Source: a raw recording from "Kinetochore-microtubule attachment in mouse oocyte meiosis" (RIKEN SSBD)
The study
The authors ask how the stability of attachments between kinetochores and microtubules is controlled during meiosis I in mouse oocytes, looking at Aurora B/C kinase, PP2A-B56 phosphatase and the stretching of bivalents.

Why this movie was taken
It is one of a set of live oocytes expressing mNeonGreen-Nsl1, PP2A-B56ε-mNeonGreen or PP2A-B56ε-mNeonGreen-Nsl1, presumably to compare the phosphatase subunit with and without fusion to the kinetochore protein Nsl1. Which construct this oocyte had is not recorded. Left: confocal fluorescence, maximum projection of 17 planes 1.5 µm apart; green is the fusion, magenta is H2B-mCherry (chromosomes). Right: transmitted light, middle plane only. 0.068 µm per pixel, 30 µm field; 90 frames about 10 min apart, 0 to 891.7 min. The meiotic stage at the first frame is not recorded. The projection hides depth. Whole-field jumps are probably re-centring of the microscope. Images are smoothed, with gamma 0.8 and one fixed contrast per channel; bleaching is uncorrected, and a weak channel can show mostly background. Nobody selected this recording for what it shows, so it may be uneventful.

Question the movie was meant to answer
Where is the green fusion, and how do its signal and the chromosomes' arrangement behave over time in this oocyte?

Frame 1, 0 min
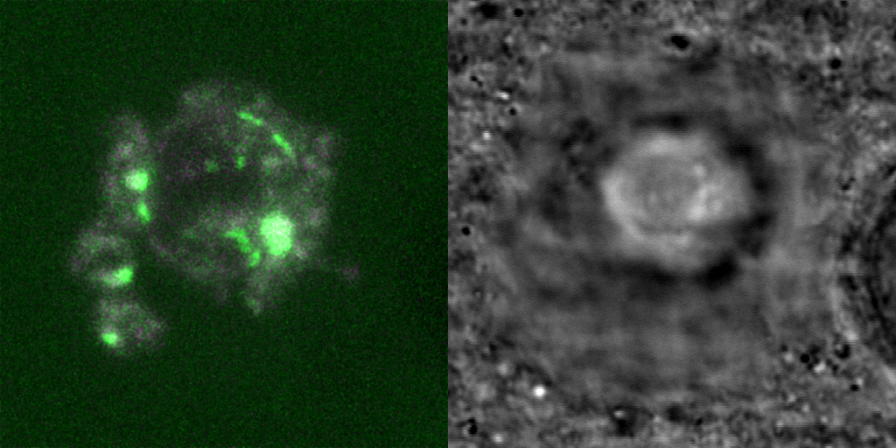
This is a mouse oocyte entering, or about to enter, meiosis I. Its homologous chromosomes are paired as bivalents, whose kinetochores must attach to spindle microtubules from opposite poles. Aurora B/C phosphorylates the outer kinetochore and loosens attachments, while PP2A-B56 opposes it; stretching of correctly attached bivalents is thought to help stabilise them. Nsl1 belongs to the Mis12 complex, so fusing B56ε to it should tether the phosphatase at kinetochores. The movie follows where this oocyte's unidentified fusion sits as the chromosomes organise.

For now the chromosomes look still nuclear, or only just released. A nucleolus about 10 µm across persists in transmitted light, within a smooth, organelle-poor zone of roughly germinal-vesicle size, though I cannot trace an intact envelope. H2B-mCherry shows loose, uncondensed-looking chromatin draped around the nucleolus and extending to one side, with no separate bivalents or spindle-like arrangement. The fusion is concentrated in compact foci and short streaks on this chromatin, several against the nucleolar rim. These are probably clustered centromeres, which in other mouse oocytes gather at the nucleolus; the largest patch, also H2B-rich, may be a chromocentre. Such foci suggest kinetochore targeting, favouring an Nsl1-containing construct without proving it.

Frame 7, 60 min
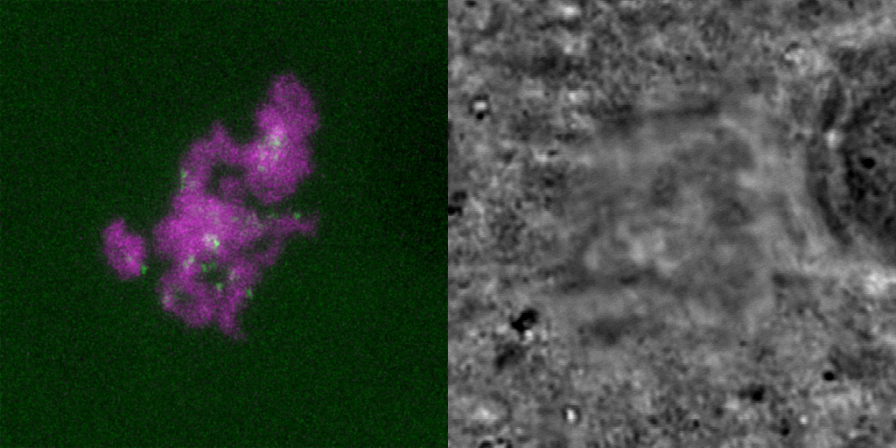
The oocyte breaks down its germinal vesicle and resumes meiosis I. A smooth nuclear outline is visible at 30–40 min, so the nucleus was still intact, which settles my earlier uncertainty. By 50 min that boundary has faded and the nucleolus has shrunk to about half its width; by 60 min the nucleolus is gone. CDK1 probably drives both steps by phosphorylating lamins, pores and nucleolar proteins.

The chromatin loses its nucleolar scaffold and gathers into denser, lumpy masses, with one clump still apart and individual bivalents unresolved. H2B-mCherry roughly doubles in brightness between 40 and 60 min while the chromatin's area halves and its summed signal rises by less than a tenth, so this is mainly compaction, not new loading.

The fusion leaves the chromatin abruptly: its signal there falls by about three quarters between 40 and 50 min, including both the bright patches and a fainter coat that covered all the chromatin. Small, faint foci remain. A halo of fusion fills the nuclear region at 40 min and is gone by 60 min, so nuclear protein probably dispersed into the much larger cytoplasm as centromere clusters separated. The surviving foci could be kinetochores, but the loss makes the earlier patches weaker evidence for stable Nsl1 tethering.

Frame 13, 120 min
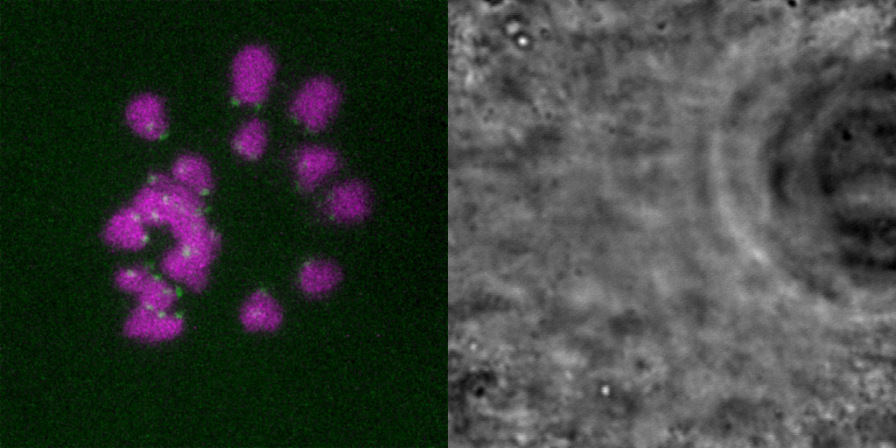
The oocyte's chromosomes individualise and spread in early prometaphase I. From 60 to 80 min the tangled chromatin shortens into thick arms and blocks, probably through condensin-driven compaction. The fastest resolution comes between 80 and 100 min, when one large mass separates into about five bodies. By 120 min eight compact bodies about 2–3 µm across, probably single bivalents, lie around a chromosome-poor centre, while the rest remain crowded along one side.

In other mouse oocytes, a growing microtubule ball pushes bivalents to its surface; that probably explains the spreading here, although microtubules are unlabelled.

The fusion persists as small foci, mostly at chromosome edges. Several separated bivalents carry them on the side facing the centre, and one has two foci on the same side at 100 min. This strengthens the kinetochore interpretation, but B56ε can also reach kinetochores without Nsl1, so the construct remains uncertain. The bivalents show no clear stretching or aligned plate, so stable biorientation has probably not been established.

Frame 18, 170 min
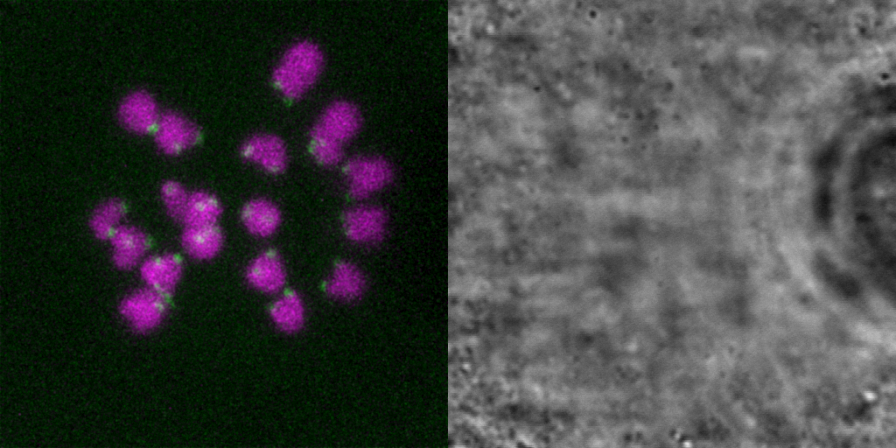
The oocyte finishes individualising its bivalents but has not aligned them, so it remains in prometaphase I. The crowded mass loses a bivalent at its edge by 130 min, opens into a chain by 140 min and breaks into small groups by 160 min. By 170 min about 19 bodies can be counted, close to the 20 bivalents expected in mouse, though a few still overlap. The already separated bivalents move little, so this is mainly the crowded side catching up, probably as microtubule contacts and chromosome motors pull neighbours apart. Some now project into the formerly empty centre; they could lie above or below a microtubule ball.

The fusion remains in discrete foci, often paired, as expected of kinetochores. Many outer bivalents still turn these inward, probably toward microtubules. From 140 min one inner bivalent carries foci near opposite ends, a possible early step toward biorientation, but it does not lengthen steadily. No spindle axis or general stretching is evident.

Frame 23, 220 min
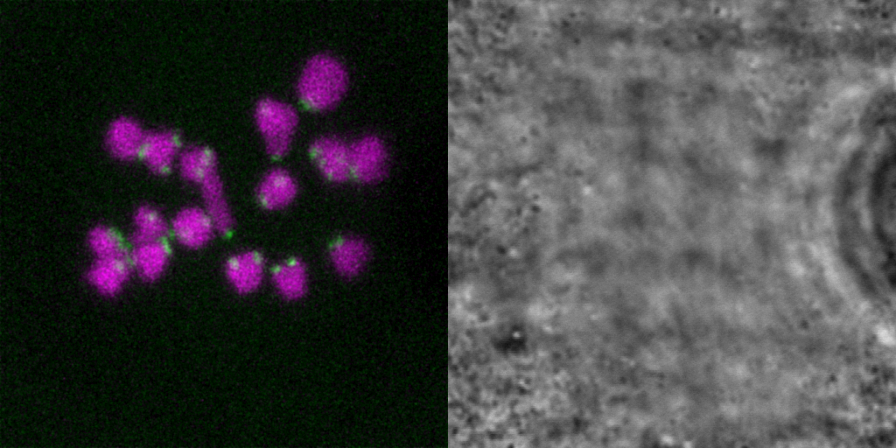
The oocyte's kinetochores now appear to pull on the chromosomes strongly enough to deform some, although the cell remains in prometaphase I without an aligned plate. Bivalents shift modestly until 190 min, then rearrange faster. By 200 min a focus of the fusion protrudes from the inner cluster; by 210 min it leads a tapering tail, and by 220 min a thin chromosome about 5 µm long is exposed, roughly twice the usual length. Its tip position suggests that a microtubule-attached kinetochore is pulling while chiasmata or opposing contacts resist. The other end overlaps a neighbour, so biorientation is not proven; rotation or overlap could exaggerate the stretch.

A second bivalent becomes pear-shaped with a focus at its inner tip, while others regroup and the ring opens. Together these suggest rising, uneven force as the unlabelled spindle organises, probably before any common axis is established. The foci persist on compact and stretched chromosomes, supporting kinetochore localisation but not identifying the construct.

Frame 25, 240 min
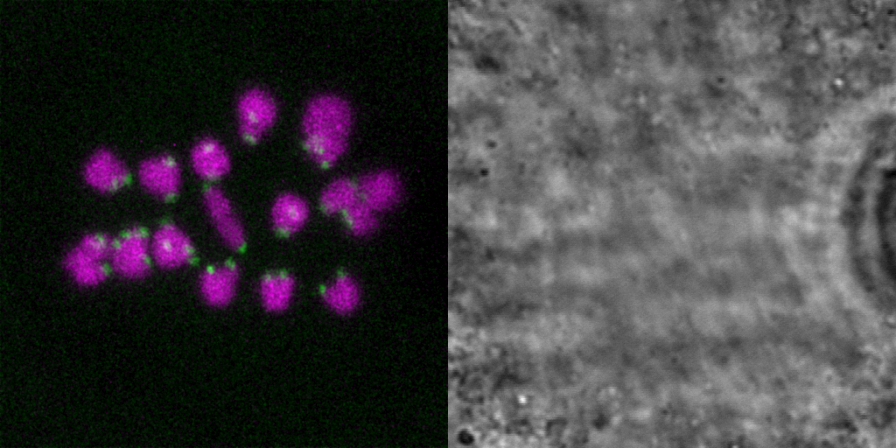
The oocyte now has at least one bivalent that looks bioriented, while the others remain unaligned in prometaphase I. The stretched bivalent separates from the overlapping neighbour by 230 min, revealing a fusion focus at each end, although the upper one lies close to that neighbour. Its foci stay about 4.7 µm apart at 230 and 240 min while it tilts about 10°. This steady length suggests that opposing microtubule pulls are balanced by chiasmata holding the homologues together, and makes simple rotation into view a less likely explanation.

Elsewhere, force is still local and reversible. The pear-shaped bivalent shortens its tapered tip by 240 min. Several peripheral bivalents keep two foci on small projections facing inward, arms outward, like the belt seen around forming spindles in other mouse oocytes. Their kinetochores are probably engaged at the spindle surface, but not yet pulled fully apart. One group opens at 230 min, then closes again, so no plate is forming.

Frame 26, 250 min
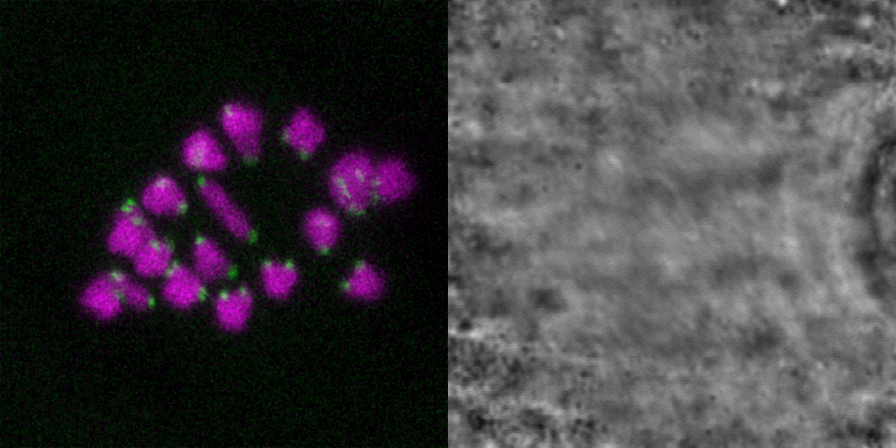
The oocyte's kinetochores are now sorting toward opposite sides on more than one bivalent, a first hint of a shared spindle axis in prometaphase I. The stretched bivalent keeps a fusion focus at each end and tilts about 12° more, with its span rising only slightly, from 4.7 to about 5 µm. Its upper end is now clear of its neighbour, strengthening the case for biorientation. Beside it, a second bivalent carries foci at opposite ends about 3 µm apart on a nearly parallel axis, and the next bivalent is similarly oriented. Probably the unlabelled microtubules are becoming bipolar there, although projection could make unrelated orientations look parallel.

The pear-shaped bivalent tapers again, its foci now roughly 3.7 µm apart, so its earlier shortening was a fluctuation in pull rather than lasting release. Two bivalents along the lower edge still turn both foci inward, and no plate has formed: attachment is progressing unevenly across the set.

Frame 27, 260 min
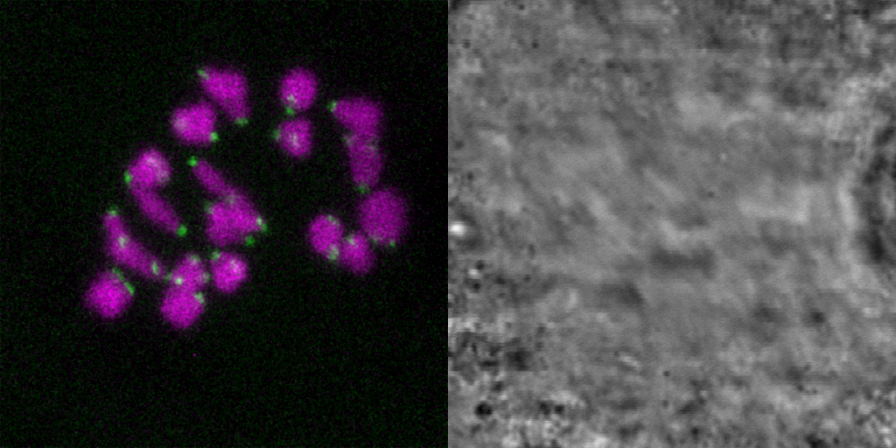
The oocyte's bivalents are coming under tension in several places at once, and more of them now share a direction, which strengthens the case for an emerging spindle axis in prometaphase I. The first stretched bivalent probably lengthens from about 5 to 6 µm between its fusion foci, although its far end now overlaps the neighbour that was parallel to it. To its left, another chromosome has become thin, with a focus at its exposed tip and its other end hidden behind a compact body. The pear-shaped bivalent tapers further, its foci about 4 µm apart and roughly parallel to these. Probably more kinetochores are gaining microtubule attachments that pull homologues toward opposite poles.

Bivalents also rearrange quickly: the crowded right-hand pair is replaced by a bent, elongated chain, which could be two touching bivalents, so its length alone does not prove stretching. Compact bivalents persist and no plate has formed, so attachment remains uneven. The foci stay at chromosome tips even under apparent tension, as expected of kinetochores.

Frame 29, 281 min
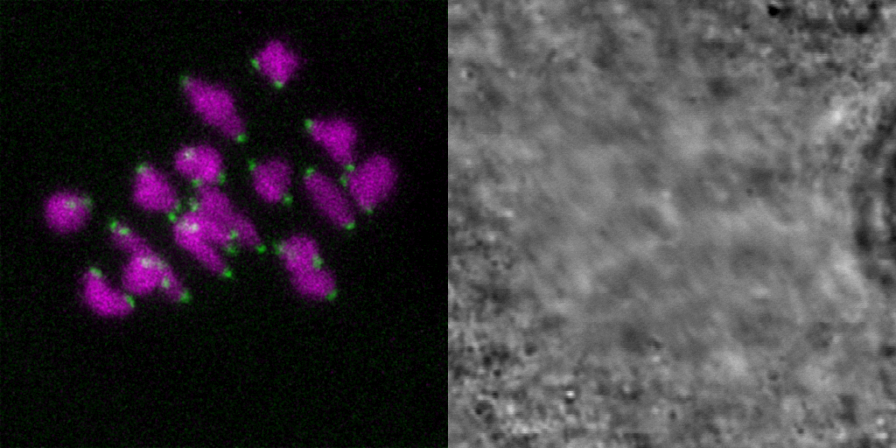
The oocyte's spindle now appears to be bipolar: most bivalents share one direction, and they are beginning to gather into a loose band across it, as expected of late prometaphase I. The ring around an empty centre is lost as bivalents move inward by 281 min. The bent chain separates by 271 min into two bivalents, confirming that its length came mainly from contact, but its lower member then shows a focus at each end, 4.5–5 µm apart. The pear-shaped bivalent extends from about 4 to 5.2 µm by 271 min and then holds, suggesting that chiasmata now balance opposing pulls. A compact bivalent near the former centre also ends with foci on opposite sides, about 3.3 µm apart, so biorientation can precede strong stretching.

Attachment remains incomplete. The topmost bivalent keeps both foci on the side nearer the group, and an unstretched one lies apart at the far left, probably still without balanced attachments. The fusion remains at the tips of stretched bivalents, with no obvious loss under tension.

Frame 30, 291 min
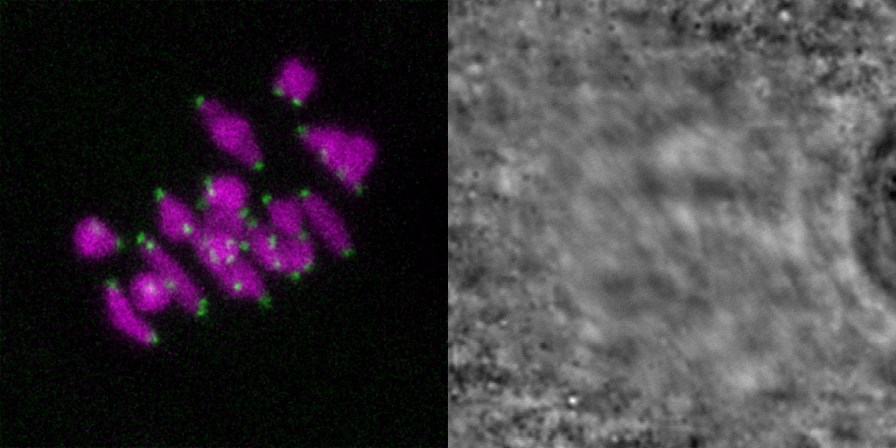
The oocyte's bivalents draw into a tighter band across the shared axis, and another of them comes under stronger tension, so late prometaphase I is advancing. The lower-left bivalent, which was bowed at 281 min with its arms bulging away from the group, is now thin and straight with a focus at each end; its span rises from about 3 to 4.5 µm. Its two foci already lay roughly along the common axis while it was bowed, so its kinetochores were probably already facing opposite poles at the spindle's surface, and stronger opposing pulls have now straightened the arms between them. Rotation into view could add to the change, and an attachment exchange is not shown here.

Relative to its neighbours, the group at the lower right moves about 3–4 µm inward and joins the central cluster, probably through pulling by kinetochore fibres or chromosome motors. The pear-shaped bivalent stays stretched, near 5.5–6 µm.

Attachment still lags at the edges: the topmost bivalent keeps both foci on its group-facing side, and the far-left one remains compact and separate. The fusion remains at the tip kinetochores, including those of the newly stretched bivalent.

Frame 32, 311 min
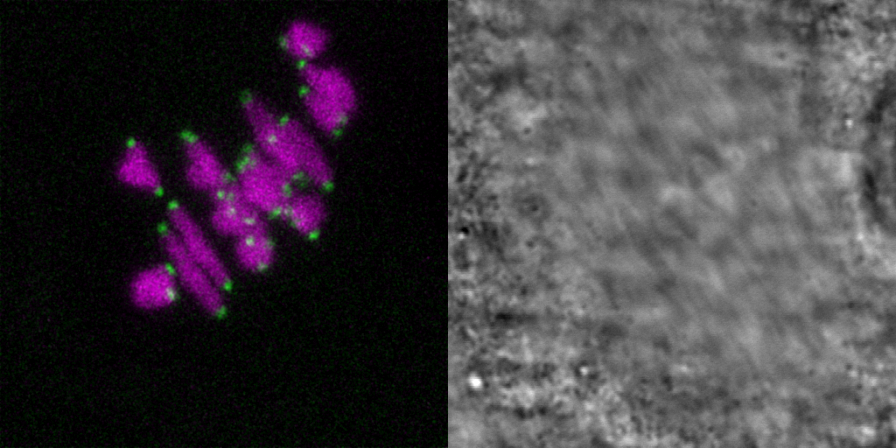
The oocyte's bivalents continue to biorient and stretch, but they have not settled into a clean plate, so this is still late prometaphase I. The two lower-left bivalents now lie parallel, with a fusion focus at each end. The outer one spans about 4.7 µm at 291 min, 6 µm by 301 min and nearly 7 µm now; its partner rises more slowly, from about 6 to 6.5 µm. Such growth in both suggests that kinetochore fibres are strengthening while chiasmata still hold the homologues together.

The far-left bivalent, compact before, shows opposed foci about 3.6 µm apart by 301 min and holds that span. It has probably gained attachments to both poles, although it remains off the band. An upper bivalent moves about 3 µm inward and joins the cluster.

Two bivalents lag: the topmost, and a compact one now exposed at the lower-left edge with both foci facing the group. The fusion persists on both stretched and unstretched bivalents.

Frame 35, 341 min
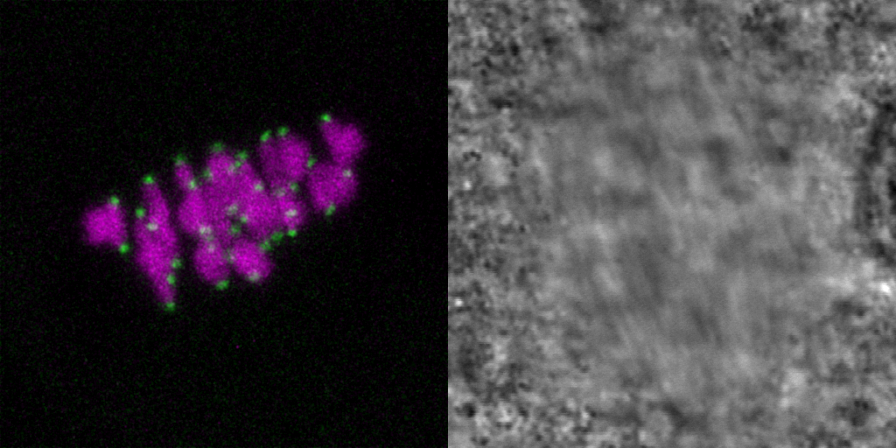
The oocyte's bivalents close up into a near-continuous plate, moving from late prometaphase I toward metaphase I. The isolated left-hand bivalent joins the stretched pair by 321 min. By 341 min three foci toward each pole suggest three overlapping bioriented bivalents, so the group's greater length need not mean further stretching. The compact laggard that faced inward at the edge spreads its foci from about 1.7 to 3.3 µm, now roughly along the common axis while its arms bulge outward. It has probably exchanged a side-facing attachment for biorientation.

The topmost bivalent moves in more gradually and turns one focus poleward, but overlap hides its partner. Bivalents and plate turn together, by about 25° for the stretched ones, and faint striations in transmitted light seem to follow, probably because the whole spindle rotates.

The kinetochores keep gaining fusion: their foci are now about twice as bright as in the hour after breakdown, while the cytoplasmic haze has faded to almost nothing. Loading from the cytoplasm would explain both, although degradation or bleaching of the free pool could contribute; bleaching alone would not brighten foci. So the fusion does not leave as bivalents stretch. No homologues have clearly separated, so chiasmata still appear to hold.

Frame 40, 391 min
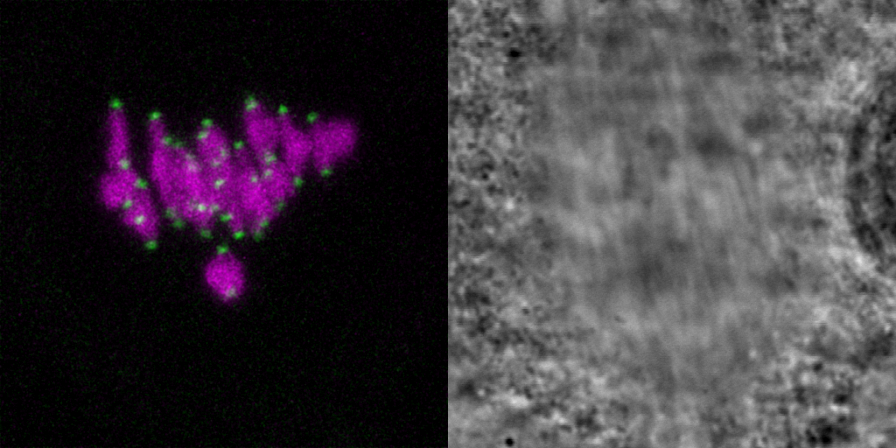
The oocyte loses alignment of one bivalent while most others stay stretched along the shared axis, so my earlier reading of a march toward metaphase I was too simple. The plate is best ordered at 351–361 min, with slender parallel bivalents spanning up to about 6.5 µm. A compact body at the lower edge then bulges out by 371 min and is clear of the plate by 381 min. It lies about 7 µm from the plate's middle, but the gap narrows by 391 min, a possible start of return.

It carries foci on its plate-facing and poleward sides, about 3 µm apart, suggesting a whole bivalent rather than a separated homologue. Its round shape implies weak tension. Probably one kinetochore lost or weakened its attachment and the nearer pole pulled the whole bivalent, perhaps through Aurora B/C correction. The fusion remains on both ends, so its visible loss is not the cause.

At the left, bivalents overlap in a staggered chain, so its length alone does not show extra stretch.

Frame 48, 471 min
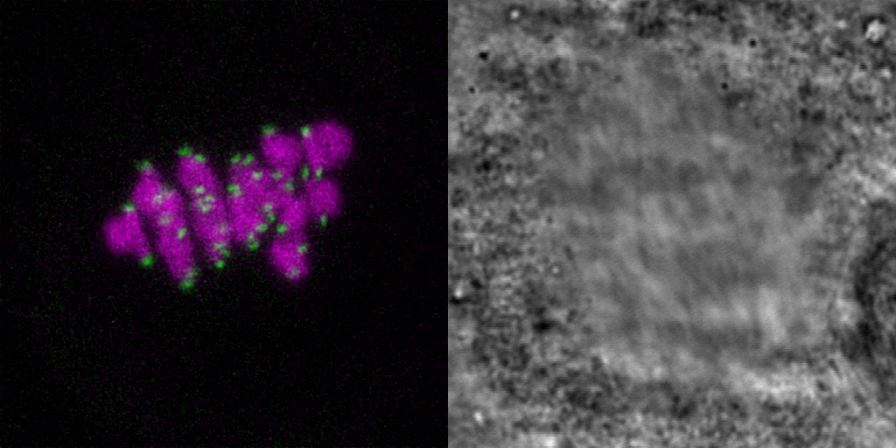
The oocyte keeps its bivalents in a loose, shifting plate, with no homologues clearly separating some seven hours after breakdown. Individual bivalents move poleward and merge back at different times: one protrudes at 401 min and another at 421 min, while the far-right one stands apart at 411–431 min and rejoins by 441 min. Probably kinetochore fibres keep changing length and attachment, so alignment is dynamic.

The displaced bivalent returns only partway. It touches its neighbours by 421 min but stays compact, still about 6 µm from the line between the edge bivalents at 471 min; contact comes partly from neighbours extending toward it. Its foci remain 2–3 µm apart, so balanced tension has probably not been restored.

Edge bivalents place foci along the spindle axis while their arms bulge outward, probably excluded from dense microtubules. Plate and bivalents tilt together by about 10°, suggesting spindle rotation. Columns 8–9 µm long contain mid-length foci, so they are probably staggered bivalents rather than extreme stretch. The fusion persists at kinetochores throughout.

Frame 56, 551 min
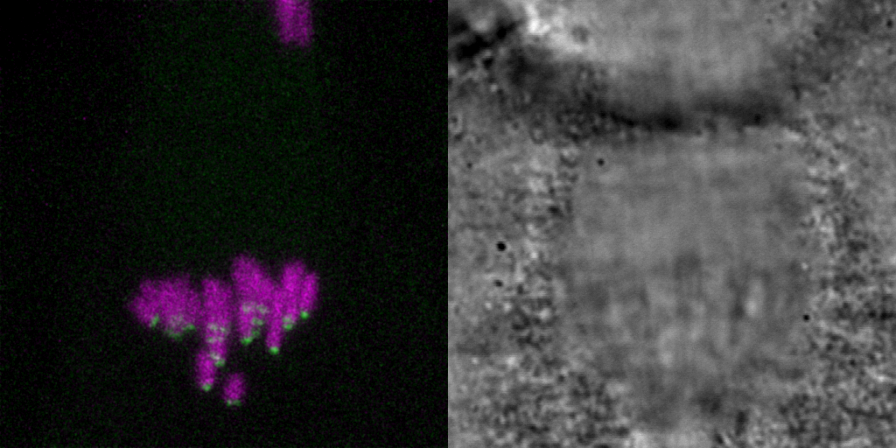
The oocyte enters anaphase I: its homologues part, about eight hours after nuclear breakdown. Until 511–521 min foci remain scattered through the plate, although the displaced bivalent nearly regains its place. At 531 min the plate is at its tightest, about 6.5 µm along the spindle instead of 10 µm, and almost all foci fall into two poleward rows about 5 µm apart. Most bivalents are therefore probably bioriented for the first time. By 541 min the rows stand nearly 7 µm apart with striations along the axis, so anaphase is probably starting, although one bivalent still bulges from one edge.

By 551 min about 14 µm separates the two chromosome sets. APC/C-activated separase has probably cleaved arm cohesin, releasing chiasmata, while kinetochore fibres shorten and the spindle elongates. In the retained set, fusion foci lead and arms trail; two chromosomes run ahead toward the pole. The other set lies beyond a new curved boundary, probably a forming polar body, but is mostly out of view, so equal segregation cannot be judged.

The fusion stays at kinetochores, but the foci are about a third dimmer than at 541 min although still well separated, so crowding does not explain it; partial release or greater depth could. A faint haze fills a spindle-wide column between the sets. It could be midzone fusion, or cytoplasm free of organelles.

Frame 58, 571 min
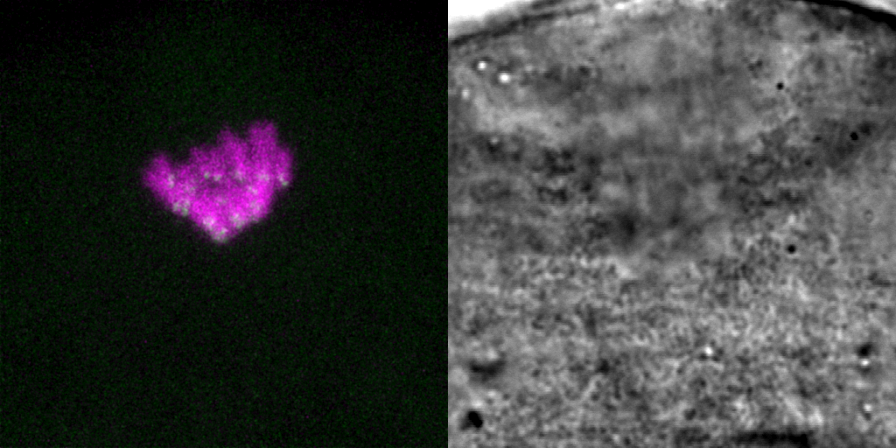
The oocyte gathers its retained homologues into one compact cluster, as expected of late anaphase to telophase I. The two chromosomes that ran ahead at 551 min join the main group by 561 min, and by 571 min the gaps between arms have closed into a wedge pointing poleward. The set narrows from about 13 to 10 µm, probably because kinetochore fibres converge at the pole while chromosomes adhere to one another. The early leaders therefore probably reflect uneven timing, not lasting missegregation. H2B-mCherry brightens with this packing, which overlap alone could explain.

Fusion foci mostly still lead, with arms trailing toward the division site, but several now lie inside the wedge. They dim only slightly beyond the level already reached at 551 min, when chromosomes were well separated, so packing is not the main cause of the weaker signal. Some fusion may leave kinetochores as anaphase begins, but a deeper chromosome set would also look dimmer. Meanwhile the cytoplasmic haze starts to recover. Some close pairs could be sister kinetochores, which normally stay together through meiosis I. The partner set is out of view, so polar body closure and equal segregation remain unverified.

